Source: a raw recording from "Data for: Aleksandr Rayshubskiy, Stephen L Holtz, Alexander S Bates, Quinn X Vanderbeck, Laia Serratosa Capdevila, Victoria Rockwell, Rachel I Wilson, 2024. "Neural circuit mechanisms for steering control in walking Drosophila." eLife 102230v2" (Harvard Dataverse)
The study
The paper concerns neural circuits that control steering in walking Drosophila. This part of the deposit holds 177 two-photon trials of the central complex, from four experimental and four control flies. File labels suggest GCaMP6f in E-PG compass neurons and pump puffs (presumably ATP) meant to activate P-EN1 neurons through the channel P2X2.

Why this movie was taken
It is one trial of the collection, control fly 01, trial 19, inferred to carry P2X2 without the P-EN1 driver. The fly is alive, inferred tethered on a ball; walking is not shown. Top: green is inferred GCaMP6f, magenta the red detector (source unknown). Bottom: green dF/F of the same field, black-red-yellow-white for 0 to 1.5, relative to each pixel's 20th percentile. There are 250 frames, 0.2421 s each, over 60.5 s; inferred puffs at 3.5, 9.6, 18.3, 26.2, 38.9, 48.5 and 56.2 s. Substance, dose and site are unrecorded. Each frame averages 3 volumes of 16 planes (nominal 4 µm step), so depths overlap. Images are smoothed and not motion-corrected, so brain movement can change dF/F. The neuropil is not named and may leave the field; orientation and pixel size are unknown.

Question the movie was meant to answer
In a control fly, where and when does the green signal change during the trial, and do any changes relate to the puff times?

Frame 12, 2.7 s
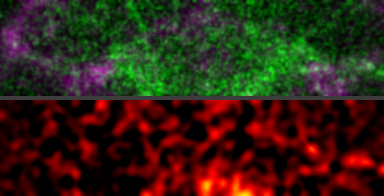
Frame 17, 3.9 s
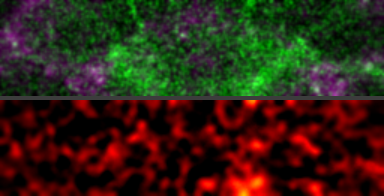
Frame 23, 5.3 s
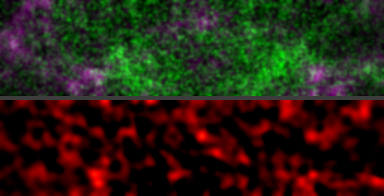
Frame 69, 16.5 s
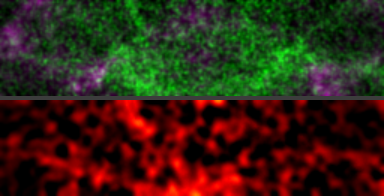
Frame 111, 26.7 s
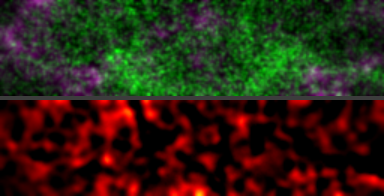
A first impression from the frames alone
Lower-arc E-PG activity recurs with almost clock-like spacing of about 5 s, apparently not reset by puffs. The kymograph and notes give twelve onsets (about 2.7, 7.9, 11.9, 16.5, 21.6, 27.0, 32.3, 37.4, 43.0, 48.1, 54.2 and 59.5 s), spaced about 4-6 s apart. From 21.6 s on, nearly all gaps are 5.0-5.6 s. Free turning would be expected to return a heading bump less regularly. Cycles containing a puff (mean about 5.2 s) and cycles without one (about 5.0 s) are alike, so puffs do not visibly reset the timing. A steadily moving or oscillating visual cue, rhythmic turning, or a slow internal rhythm of arousal or network state could set this pace. The early gaps include the shortest (4.0 and 4.6 s), so a fixed external timer is not the obvious answer.

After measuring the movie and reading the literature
Fly compass signal swings about every five seconds
In one 60-second trial of one control fly, compass-neuron activity lit the same part of the ring 12 times, about 5.2 seconds apart, most often seeming to swing away and come back, with no visible change of pace from air-pump puffs.

What cannot be settled comes first: ball movement, any visual cue and further trials of this fly were unavailable, so why the rhythm occurs and whether it repeats are untested.

E-PG neurons carry one patch of activity, the bump, which moves round the ellipsoid body as a fly turns. In this control trial all 12 episodes listed by the first reader are present at the lower arc. They start 5.15 s apart on average (CV 0.10, 11 gaps). The last seven gaps vary by 3-4%, but that stretch was chosen after looking; early gaps fall to 3.9 s, and episode ends and centres are looser. It is a rhythm rather than a clock. Chance is unlikely for one trial (P 1.5e-5 to 0.002 under two dead times) but not after choosing among 177.

What does the bump do between visits? Decoded position comes back without a net turn in 9 of 11 gaps with the main settings and 7-9 across 24 settings; the remainder decode as full turns. Simulated one-way circling gives no returns at measured signal strength, and rarely above 5 when most of the ring is invisible. The bump therefore mostly swings away and back. Direct sight of it is weaker: outward signal in the left arm follows 5 of 12 episodes, but inward signal precedes only 3 and is no stronger than peaks in control patches. Activity that merely fades in and out would also look like returning and was not simulated.

Projection matters. Each frame averages three volumes and overlapping depths, and the ring is cut off below. This could hide travel and distort direction, and it makes the lower arc look isolated. It could not create a 5 s recurrence, since frames are 0.24 s; motion and display checks also fail to produce it. Red correlates weakly with green in the region (0.35), so slight movement or bleed-through remains.

Puffs do not visibly change the pace: 5.08 s with (7 cycles) and 5.27 s without (4). Changes of several tenths of a second would be missed. Puffs were timed by hand, and no effect is expected without the P-EN1 driver.

None of three informative movies from two other flies shows the rhythm; two more could not test it.

The source paper says the bump follows turning and often moves spontaneously in controls; I found no period mentioned. Alternating turns are described in ants. What is left as new is the regular return in one trial. Rhythmic turning is my best guess at 50%; an unbalanced ball or an internal rhythm remains possible. Ball yaw would decide.

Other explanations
1. Rhythmic appearance and fading of activity at the lower arc without a travelling bump, or an internal network or arousal rhythm without turning: about 17%. It would also decode as returns and was not simulated; outward travel after 27.6 and 43.5 s argues against pure fading.
2. Mechanically paced yaw (unbalanced ball, rig rhythm): about 13%. For: tight late onsets. Against: gaps down to 3.9 s, 0 of 3 informative movies. Not testable here.
3. One-way circling throughout: about 6%. For: average order lower arc, left, top; 2-4 of 11 gaps decode as full turns. Against: checks.
4. Mixed circling and reversals with no true rhythm, or chance regularity in a selected trial: about 8%. P values uncorrected.
5. Imposed moving cue: about 5%. Methods passages read mention no display.
6. Motion, focus or display artefact, or puff drive: about 1%.

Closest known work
Nearest opened: PMC12279373 (same data): bump follows turning and moves spontaneously in controls; no period reported. Left as new: 12 recurrences at about 5.2 s with mostly returning motion, in one trial.
PMC13641763 (opened, passages): ant behaviour and a model with lateral accessory lobe oscillators plus compass steering; same idea of alternating turns, no compass imaging.
PMC10881393 (opened, passages): E-PG heading compared with a goal to steer; the periodic element found was experimenter-imposed bar jumps every 2 min.
PMC4205811 (not opened, abstract): 15-degree body saccades, much faster and smaller.
PMC4704792 and PMC6320684: tried, not in the open collection, so not compared.

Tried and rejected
Motion, bleaching, duplicate-frame, saturation artefacts. Full puff reset. Rhythm across the dataset. One-way rotation throughout. Strict clock over the whole trial. My first-draft claim that flank crossings alone prove reversals is withdrawn: inward peaks are no stronger than control-patch peaks. The sweep slopes of a check are partly forced by event timing and are not used. The simulation uses an idealised bump and independent noise and did not include flicker without travel.

